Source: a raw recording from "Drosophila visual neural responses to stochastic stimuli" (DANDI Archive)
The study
The authors altered ion channel expression in single neuron types of the fly motion-detection circuit and asked how the timing of excitatory and inhibitory inputs relates to the speed tuning of motion detection. Mi1 is an excitatory medulla input to T4, the direction-selective cells for light edges.

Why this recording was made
It belongs to a set of Mi1 axon recordings from control flies and flies with Mi1 expressing NaChBac or slowpoke. This living female Drosophila melanogaster expresses the bacterial sodium channel NaChBac in Mi1. Two-photon imaging (930 nm) of Mi1 axons in the optic lobe; one greyscale panel shows GCaMP6f, brighter as calcium rises. The session used visual stimuli, but what was shown during this clip is not stored. Stripes or uniform flicker are probably stray stimulus light. 195 frames, 0 to 59.69 s, about 0.31 s apart, each an average of 4 raw frames (7603-8382 of 11577), so faster changes are blurred. Times assume 13 Hz; the series header says 3 Hz, taken as an error. Frames appear already motion-corrected (black margins or jumps possible); bleaching not corrected; fixed contrast, 1 px smoothing, enlarged 2x. Scale not recorded; orientation uncertain.

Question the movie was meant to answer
Does calcium in Mi1 axons expressing NaChBac change during a session with visual stimuli and, if so, where, when and with what time course?

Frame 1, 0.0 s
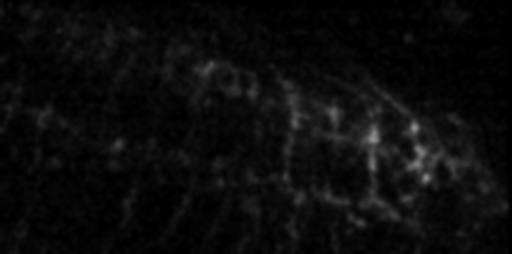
Mi1 is a columnar medulla neuron, and each visual column normally holds one. In other work, the cell takes input from the lamina neuron L1, whose glutamate inhibits it through a chloride channel, GluClα. Brightening quiets L1 and helps release Mi1, but its light response survives loss of that channel in Mi1 alone and also needs GABA receptors (PMC6845231), so L1 is one route among several. Mi1 depolarises as an ON cell and excites T4 dendrites in the deepest medulla layer with acetylcholine. Calcium entering through its voltage-gated channels drives release. NaChBac adds a slowly inactivating sodium current that opens on depolarisation and often produces long plateaus, yet it made Kenyon cells less excitable (PMC12487611), so its effect here can't be assumed. The recording can show whether axonal calcium changes at all and how long it stays raised.

At the start, GCaMP6f reports low calcium in most of the neurites. A few roughly parallel processes, probably Mi1 axons running through their columns, carry local swellings and join side branches at two levels, which fits stratified arbors, though I can't assign medulla layers without known orientation. Signal is strongest in two or three neighbouring processes toward one side and faint elsewhere. That could mean higher resting calcium there, but uneven expression or the tilt of the optical section would look the same. One frame cannot separate rest from activity.

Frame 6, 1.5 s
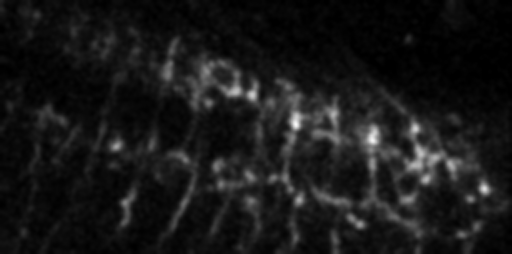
The Mi1 axons now take up calcium together. For the first 1.2 s GCaMP6f hardly changes, then within a single 0.3 s frame it nearly doubles on average, in the vertical processes and in the arbors at both levels. The step is not equal everywhere: thin axon segments below the lower arbors and the central swelling rise most fully, while the dim columns at one end of the row have barely begun. Processes that were barely visible gain proportionally more than the two or three that were already bright. Extra indicator alone would not shrink that proportional gain, so the bright ones more likely had higher calcium already, or an indicator closer to its limit.

A shared depolarisation, opening voltage-gated calcium channels along each axon, would explain this best. A widespread light increment acting through L1 could supply it, with NaChBac perhaps making the onset steeper, but no stimulus record or control is available to test either. A thin fibre along the neuropil edge gains little in the same frame, which argues against a simple illumination change. A small focus shift could contribute, though most arbors keep their shape and position.

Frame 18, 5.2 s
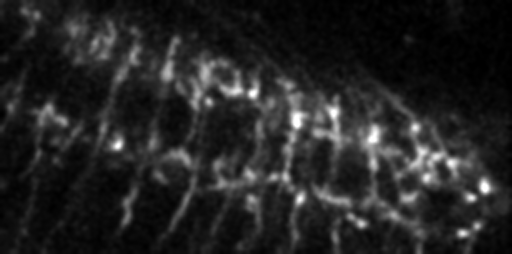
The Mi1 axons keep gaining calcium after the first step, quickly until about 2.5 s and then more slowly. Only about half of the rise came in the 1.5 s frame. The central swelling, the swelling at the tapering end and the axon segments below the lower arbors are close to full by 2.5 s, while arbors and the shafts between them still climb at 5.2 s. The dim columns at the far end join late: their process and the arbor beside it gain most of their signal from about 2.2 to 3.4 s. In other work, Mi1 shown a 5 s flash peaks and then decays to a plateau within 2 s (PMC6845231). Here no early peak appears, so calcium entry is probably sustained, by continuing light drive or with help from NaChBac, which is untested.

Fine fibres along the neuropil edge also brighten gradually. They may fill slowly with calcium because they are far from the synaptic layers, or come into focus. Sideways movement is too small to explain the late gain at the dim end, but movement in depth could add to it.

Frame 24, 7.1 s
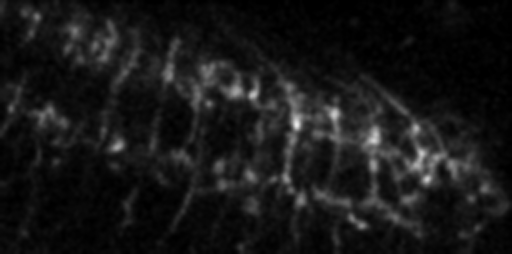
Mi1 axons now lose signal together, probably because calcium entry stops. GCaMP6f stays near its plateau until 6.5 s, apart from a small dip at 5.8 s that recovers and is largest at the dim end, probably movement. It then falls to about half of its range over the next two frames in the upper and lower arbors of most columns. About 0.6 s to half is compatible with indicator and calcium clearance once entry ends, and would follow if a light decrement let L1 inhibit Mi1 again. Any NaChBac-supported depolarisation did not hold calcium at its plateau, but the stimulus is unknown.

The loss differs between compartments. The swelling at the tapering end and the axon segments below the lower arbors keep only a fifth or so of their rise by 7.1 s, while arbors keep nearly half and the central swelling more. Small compartments have more membrane per volume and can clear calcium faster, as shown for small synaptic terminals elsewhere (PMC4205119), though a focus shift could add to it. A thin fibre along the neuropil edge dims least, as expected if it follows calcium slowly.

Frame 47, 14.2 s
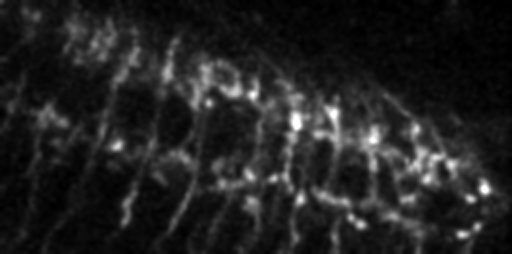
The Mi1 axons finish losing calcium and then take it up again, so the high state at 1.5 to 6.5 s was probably one phase of a repeating or intermittent drive. After the steep loss, GCaMP6f declines more slowly and is low from about 9 s until 11.1 s. It begins to rise at 11.4 s, reaches half of its range by 11.7 s and is near its new high by 12.9 s, with a brief dip at 13.5 s. The slower end of the fall could reflect clearance, or calcium entry that wanes gradually. Lingering NaChBac current could contribute, but a control is needed.

The swelling on the central axon dims and recovers about threefold in place, which favours calcium over movement. The processes that were brightest at the start again keep the most signal at the low, suggesting higher resting calcium or expression. At 11.4 s the axon segments below the lower arbors and the tapering-end swelling have gained more of their range than the arbors have, and the far dim columns lag, much as in the first rise. Thin compartments therefore seem to fill first, as they emptied first. Alternating light is a plausible drive, but unrecorded.

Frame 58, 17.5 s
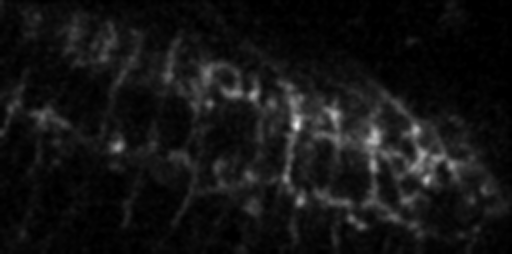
The Mi1 axons end a second sustained calcium rise much as they ended the first, which makes a periodic drive more likely. GCaMP6f climbs to a maximum near 15.4 s, stays high in most columns until 16.3 s, then falls from 16.6 s to about a third of its range by 17.5 s in both arbor levels. The two falls begin about 10 s apart, roughly the spacing of the two rises, with each high state lasting near 5 s. Alternating light and dark acting through L1 could set this rhythm; a self-sustained NaChBac plateau would less readily keep such timing, though two cycles cannot exclude it.

The order of loss repeats as well. The tapering-end swelling keeps only about 15% of its rise by 16.9 s and the axon segments below the lower arbors about 30%, when arbors still hold nearly 60% and the central axon more. Random focus drift would not readily repeat this order, so faster clearance in small compartments is the better reading. The edge fibre dims slowly and stays traceable. A process at the opposite end appears late in the plateau and fades only by 17.5 s; movement at that end could explain this.

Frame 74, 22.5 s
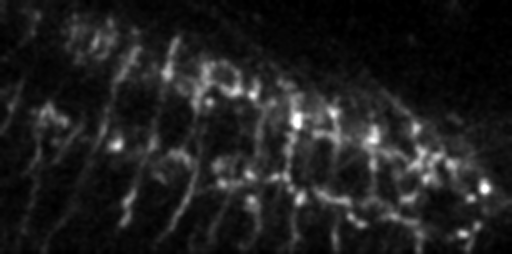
The Mi1 axons complete their calcium decline and begin a third rise, about 10 s after the second, which strengthens the case for a regular external drive. GCaMP6f keeps falling until about 20 s and stays low through 21.2 s, then gains over 40% of its range in one frame by 21.5 s and most of the rest by 22.5 s. The slow fall and quicker onset repeat. A light increment relieving L1 inhibition could open calcium channels along each axon, with NaChBac perhaps adding depolarisation, but neither is tested here.

The columns farthest from the tapering end gain much of their signal after 21.5 s, echoing their late rise in the first two cycles. A later stimulus there, slower calcium accumulation or a focus change could explain this. The axon segments below the lower arbors and the tapering-end swelling are again ahead, already at 70 to 80% of their range at 21.5 s. The edge fibre fades through the low phase and starts to brighten again only as the arbors do, and more slowly. It therefore seems to follow the calcium cycle with a lag, and is a poor fixed reference for focus.

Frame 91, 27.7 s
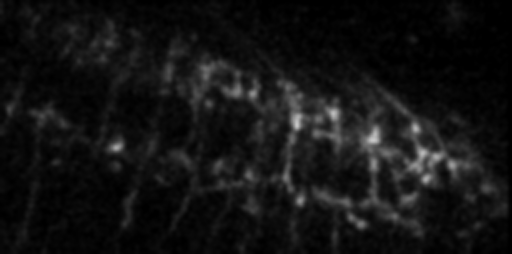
The Mi1 axons complete a third sustained calcium rise and begin losing it, again about 10 s after the previous fall, so a regular external drive remains the simplest explanation. GCaMP6f peaks near 23.4 s, dips briefly at 24.6 and 25.5 s and recovers, then falls from 26.5 s to under a third of its range by 27.7 s, ending a high state of nearly 5 s. The dips are uneven between processes, so movement probably contributes, though brief changes in drive are possible. If a light decrement restored L1 inhibition, NaChBac did not keep the axons visibly locked in their high state, though it could still shape the slow tail.

Loss follows the order of the earlier falls. The tapering-end swelling keeps about a quarter of its rise at 26.8 s and almost vanishes, the axon segments below the lower arbors keep a third, arbors more than half, and the central swelling three quarters. Three repeats make a real difference in calcium clearance likely. The edge fibre stays visible because it dims more slowly than the arbors. Slow clearance in a process far from the synapses would do this, without movement timed to the cycle.

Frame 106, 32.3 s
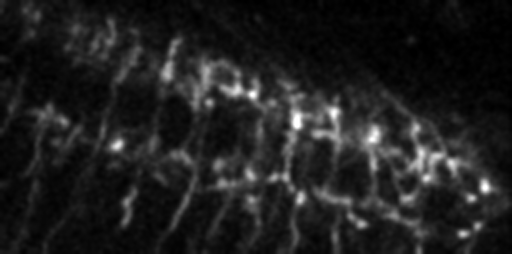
The Mi1 axons finish clearing calcium and start a fourth rise, again about 10 s after the last, so the rhythm looks driven from outside, probably by alternating light. GCaMP6f keeps falling until about 29.2 s, changes little through 31.1 s, then climbs by 31.4 s and reaches most of its new high by 32.3 s. The decline takes about 2.5 s from the end of the plateau, against about 1 s for most of the rise. Slow clearance or waning calcium entry could explain the tail, as could residual NaChBac current.

The onset is uneven within the array. Two thin axon segments below the lower arbors have already gained about 40% of their range at 31.4 s, when the shafts between arbors have gained under 20% and the far columns hardly more than 10%. Thin processes may fill faster because they have more membrane per volume, and these same segments emptied first at each fall, which makes a focus change the weaker explanation. The edge fibre is unchanged at 31.4 s and has brightened by 32.3 s, so it joins the calcium rise late and does not move against it.

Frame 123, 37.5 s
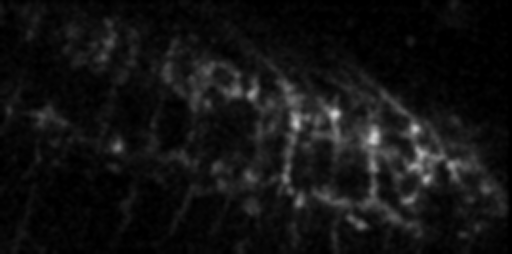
The Mi1 axons hold their fourth high-calcium state and then lose it, about 10 s after the last fall, so the drive stays regular. GCaMP6f climbs a little further to about 35 s, dips for one frame at 35.7 s, returns by 36.0 s and stays high through 36.3 s, then drops to under a third of its range by 37.5 s in both arbor levels. A plateau lasting several seconds means calcium entry was probably sustained. Its abrupt end fits renewed L1 inhibition outweighing any NaChBac current, though the stimulus is unrecorded.

The fall is not simultaneous. The tapering-end swelling has lost nearly half of its signal by 36.6 s, and the axon segments below the lower arbors are also falling, while the central swelling and the columns farther away are still bright. Edge fibres sharpen briefly at 35.7 s, but the tapering-end swelling is back at full signal in the next two frames, so that movement does not explain its lead. With the same order seen in every fall so far, faster calcium clearance in small axonal compartments is the likelier cause; an earlier local stimulus would not by itself explain their equally early rises.

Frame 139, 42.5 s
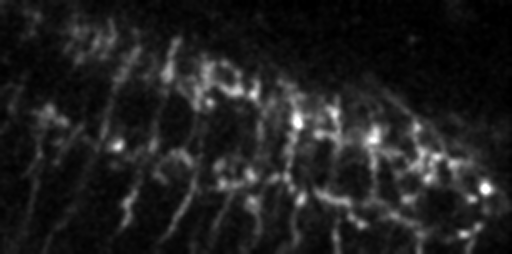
The Mi1 axons finish clearing calcium and take it up for a fifth time, again about 10 s after the last rise, so an outside drive such as alternating light still fits best. GCaMP6f falls until about 40.3 s, is still low at 41.2 s, then gains about 40% of its range in one frame at 41.5 s and most of the rest by 42.5 s in both arbor levels. The central swelling brightens several-fold in place, which favours real calcium entry. NaChBac could steepen this onset, but no control tests it.

The axon segments below the lower arbors and the tapering-end swelling are again ahead at 41.5 s, at two thirds or more of their range. The shafts between arbors lag: the central axon's shaft has gained only about 15% when its own swelling has passed half, and it fills over the next second. The shaft that stays brightest at the low also brightens with its neighbours, though less in proportion, as expected if its resting calcium is higher or its indicator nearer its limit. Calcium thus rises in all of these compartments, but at different speeds within single axons.

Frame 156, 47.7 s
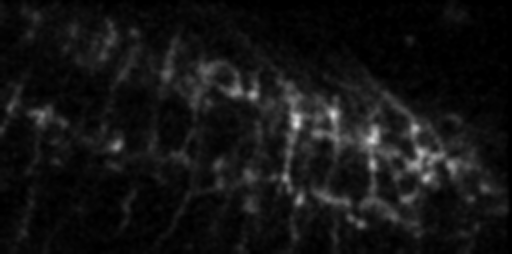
The Mi1 axons sustain their fifth high-calcium state and then lose it, again about 10 s after the last fall. GCaMP6f stays high in most columns through 46.5 s apart from a mild dip at 43.4 s, drops by 46.8 s and falls to a third of its range by 47.7 s in both arbor levels. Ongoing calcium entry followed by renewed L1 inhibition would explain this, if alternating light is the drive. NaChBac again does not hold the axons in the high state, though it could support the plateau.

The tapering-end swelling is already down to about 60% at 46.5 s and a quarter at 46.8 s, while the central swelling is still bright, repeating its earlier lead. It also dims a little at 43.4 s, when a process at the opposite end comes into view, so movement affects it. That dip is far smaller than the fall, and the lead has now come at every fall, so faster clearance remains the better explanation. At 47.7 s the central axon's swelling and shaft keep about half of their rise while most arbors keep a third or less; this repeats too and fits slower clearance there, independent of resting brightness.

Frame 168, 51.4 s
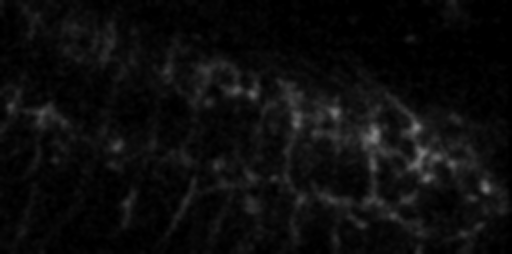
The Mi1 axons finish clearing calcium and may be starting a sixth uptake, close to the 10 s spacing of earlier rises. After the steep drop that ended the plateau, GCaMP6f falls more slowly in both arbor levels until about 50.5 s and averages no higher at 51.4 s. The first phase probably marks the end of most calcium entry. Slow pumping, or entry kept going by residual NaChBac current, could explain the tail; this recording cannot separate them.

By 51.4 s the tapering-end swelling reappears, and an oblique axon segment below the lower arbors gains a little signal. The swellings on the brightest axons and the arbors remain dim and do not yet join. The gains are small, about 15% of the usual rise, but they come in the compartments that filled first at earlier onsets, as a drive beginning late in this frame would produce. An arbor and a process at the opposite end brightened more at 51.1 s and faded again, which looks like movement at that end and not the start of a response.

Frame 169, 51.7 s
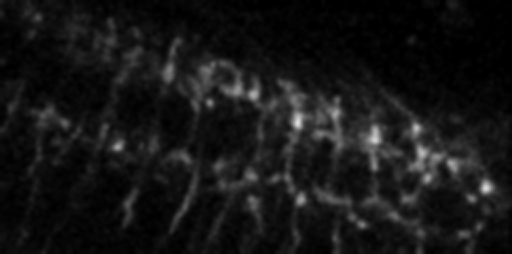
The Mi1 axons now take up calcium together for a sixth time, about 10 s after the previous rise, so the patchy start at 51.4 s was probably the leading edge of a shared response. Within one 0.3 s frame, GCaMP6f gains about 40% of its range in both arbor levels, in shafts crossing between them and in axon segments below. The central swelling brightens strongly in place and a neighbouring shaft, barely traceable before, becomes continuous, as expected if depolarisation opens calcium channels along the whole axon. Light relieving L1 inhibition could drive this, and NaChBac could sharpen it, but neither is tested here.

The rise is not uniform. An axon segment below the lower arbors and the tapering-end swelling have gained two thirds or more of their range, the central swelling more than half, and the arbors about 40 to 45%. The central axon's shaft and the arbor at the end opposite the taper lag. The bright shaft nearer the taper gains signal along both its upper and lower parts, and the edge fibre brightens slightly. All these signals move the same way at different speeds, so compartments filling at different rates explain the frame without needing a focus shift.

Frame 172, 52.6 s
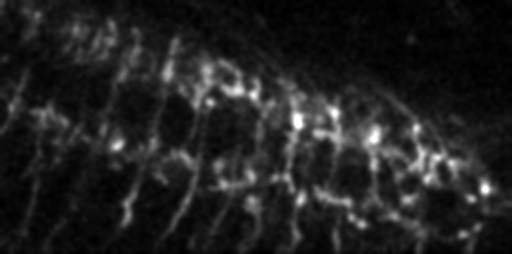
The Mi1 axons keep accumulating calcium after the sharp onset, now more slowly. GCaMP6f climbs from about 40% to over 90% of its range in the next 0.9 s, in both arbor levels and in the shafts between them. The central swelling is near its maximum by 52.3 s, while its shaft keeps filling down to the lower arbor. The bright axons near the taper gain about twofold and dimmer ones three- to fivefold over the whole rise, so a general change in illumination, which would scale them alike, is unlikely. A quick step then a slower climb would fit channels opening together at depolarisation, with continued entry outpacing clearance. NaChBac's slow inactivation could prolong that entry, but this is untested here.

The tapering-end swelling and the axon segments below gain too, though they had less left to gain; the shafts between arbors catch up last, one of them toward the opposite end becoming continuous. The edge fibre also strengthens by 52.6 s while the arbors brighten, again later than they did, which fits a slow calcium rise in a process outside the synaptic layers.

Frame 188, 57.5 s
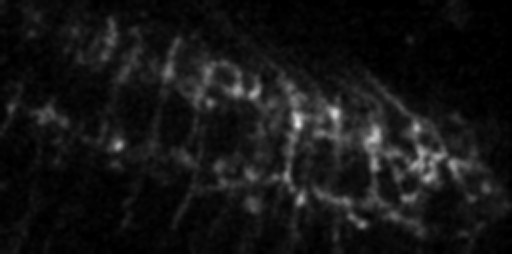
The Mi1 axons hold their sixth high-calcium state for nearly 5 s and then lose it, about 10 s after the last fall, so an outside drive still fits best. GCaMP6f dips briefly at 53.5 s, then climbs to its highest level near 56.0 s. The paired swellings in the upper arbor are still bright at 56.6 s, but signal drops to under half of its range by 57.5 s in both arbor levels. Sustained calcium entry followed by renewed L1 inhibition would explain this. Six returns from the high state show that NaChBac does not lock these axons there, but without controls its effect on the plateau or tail stays unknown.

The tapering-end swelling again leads, at 57% of its rise by 56.6 s and under 10% by 57.5 s, with the thin segments below the lower arbors close behind. The central axon's swelling and shaft still keep half or more. This order has now held at all six falls, so it probably reflects how fast each compartment clears calcium. The fibres along the neuropil edge stay traceable because they dim more slowly; they do not brighten as the arbors fade, so they give no sign of a focus shift large enough to explain the lead.

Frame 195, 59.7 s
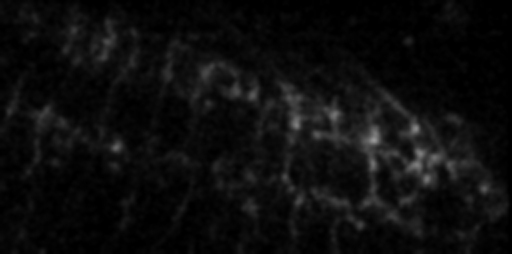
The Mi1 axons keep losing calcium after the steep drop, following the slow tail seen in earlier cycles. GCaMP6f falls gradually over 2.2 s in both arbor levels; the central swelling dims in place and its shaft is nearly lost by 59.7 s, while the next bright axon toward the taper keeps a traceable shaft. Calcium clearance or waning entry could set this pace, with residual NaChBac current a possible but untested contributor. The central shaft clears late, as it has after each plateau, but it does clear, so its persistence at 57.5 s reflects slow loss more than higher resting calcium.

The tapering-end swelling and the axon segments below the lower arbors are already close to their low level at the start of this interval and add little to the tail. The swelling flickers up by about a tenth of its range for one frame at 58.2 s, and a process at the opposite end sharpens at 59.7 s; both are probably small movements. The clip ends before another rise would be due, leaving six roughly 10 s cycles whose drive, probably alternating light, remains unconfirmed.

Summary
Mi1 carries light-increment signals through the medulla to T4. Brightening quiets L1, helping release Mi1 from glutamate-gated chloride inhibition; GABA receptors are also needed (PMC6845231). Depolarisation then opens calcium channels along its axon. NaChBac could strengthen or prolong that depolarisation.

GCaMP6f reports low calcium at the start, except in two or three axons that are already bright. Axons across the array then pass through six cycles of calcium entry and loss. Rises come near 1.5, 11.5, 21.5, 31.5, 41.5 and 51.7 s, and steep falls near 7, 17, 27, 37, 47 and 57 s. Each high state lasts about 5 s and involves both arbor levels and the shafts between them. Each rise is mostly complete within 1 to 2 s and usually creeps up further; each loss is half done in 0.5 to 0.8 s and mostly done in 2 to 2.5 s. Compartments differ: thin axon segments below the lower arbors and the tapering-end swellings rise and fall fastest, arbors are intermediate, the central axon clears late, and fibres along the neuropil edge follow slowest. Movement explains brief dips and some changes at the far end.

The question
Largely answered for where and when. Calcium does change in these Mi1 axons: most columns rise within about a frame of each other, hold for about 5 s and fall, every 10 s on the assumed 13 Hz time base; the dimmest end columns joined up to a second late in early cycles. The low frames at 0.0 and 59.7 s against the high ones at 14.2 and 32.3 s show the change, and 51.4 to 52.6 s shows an onset. Unequal, repeatable changes in place (about twofold in the brightest axons, three- to fivefold elsewhere) support calcium over illumination. A roughly 10 s rhythm with phases near 5 s also appears in a control and a slowpoke recording from other flies, so a shared stimulus protocol is the likely drive. No stimulus record confirms this, and one fly cannot show what NaChBac contributed.

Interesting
Calcium stays high for about 5 s without an early peak. In other work, Mi1 shown 5 s flashes peaks and decays to a plateau within 2 s (PMC6845231), so NaChBac could be sustaining entry. But a slowpoke fly in this set also stays raised for about 5 s, less smoothly, and continuous flicker or indicator saturation could look similar. The plateau is clear, its cause is not. Matched light steps in control and NaChBac flies, with voltage imaging, would test this.

The loss of calcium takes 2 s or more to finish. Residual sodium current could contribute, yet a slowpoke fly clears its largest responses as slowly and another NaChBac fly faster, so the tail is not a NaChBac signature. Faster sampling and a non-conducting NaChBac control would help.

The tapering-end swellings and the thin axon segments lose half their signal in 0.2 to 0.3 s, before the arbors, in all six cycles, and also rise first. Faster exchange in small compartments is the likely reason; smaller synaptic terminals show faster calcium transients elsewhere (PMC4205119). I am fairly sure of the order, less of the cause. Volume imaging with a calcium-insensitive red marker would exclude movement locked to the cycle.

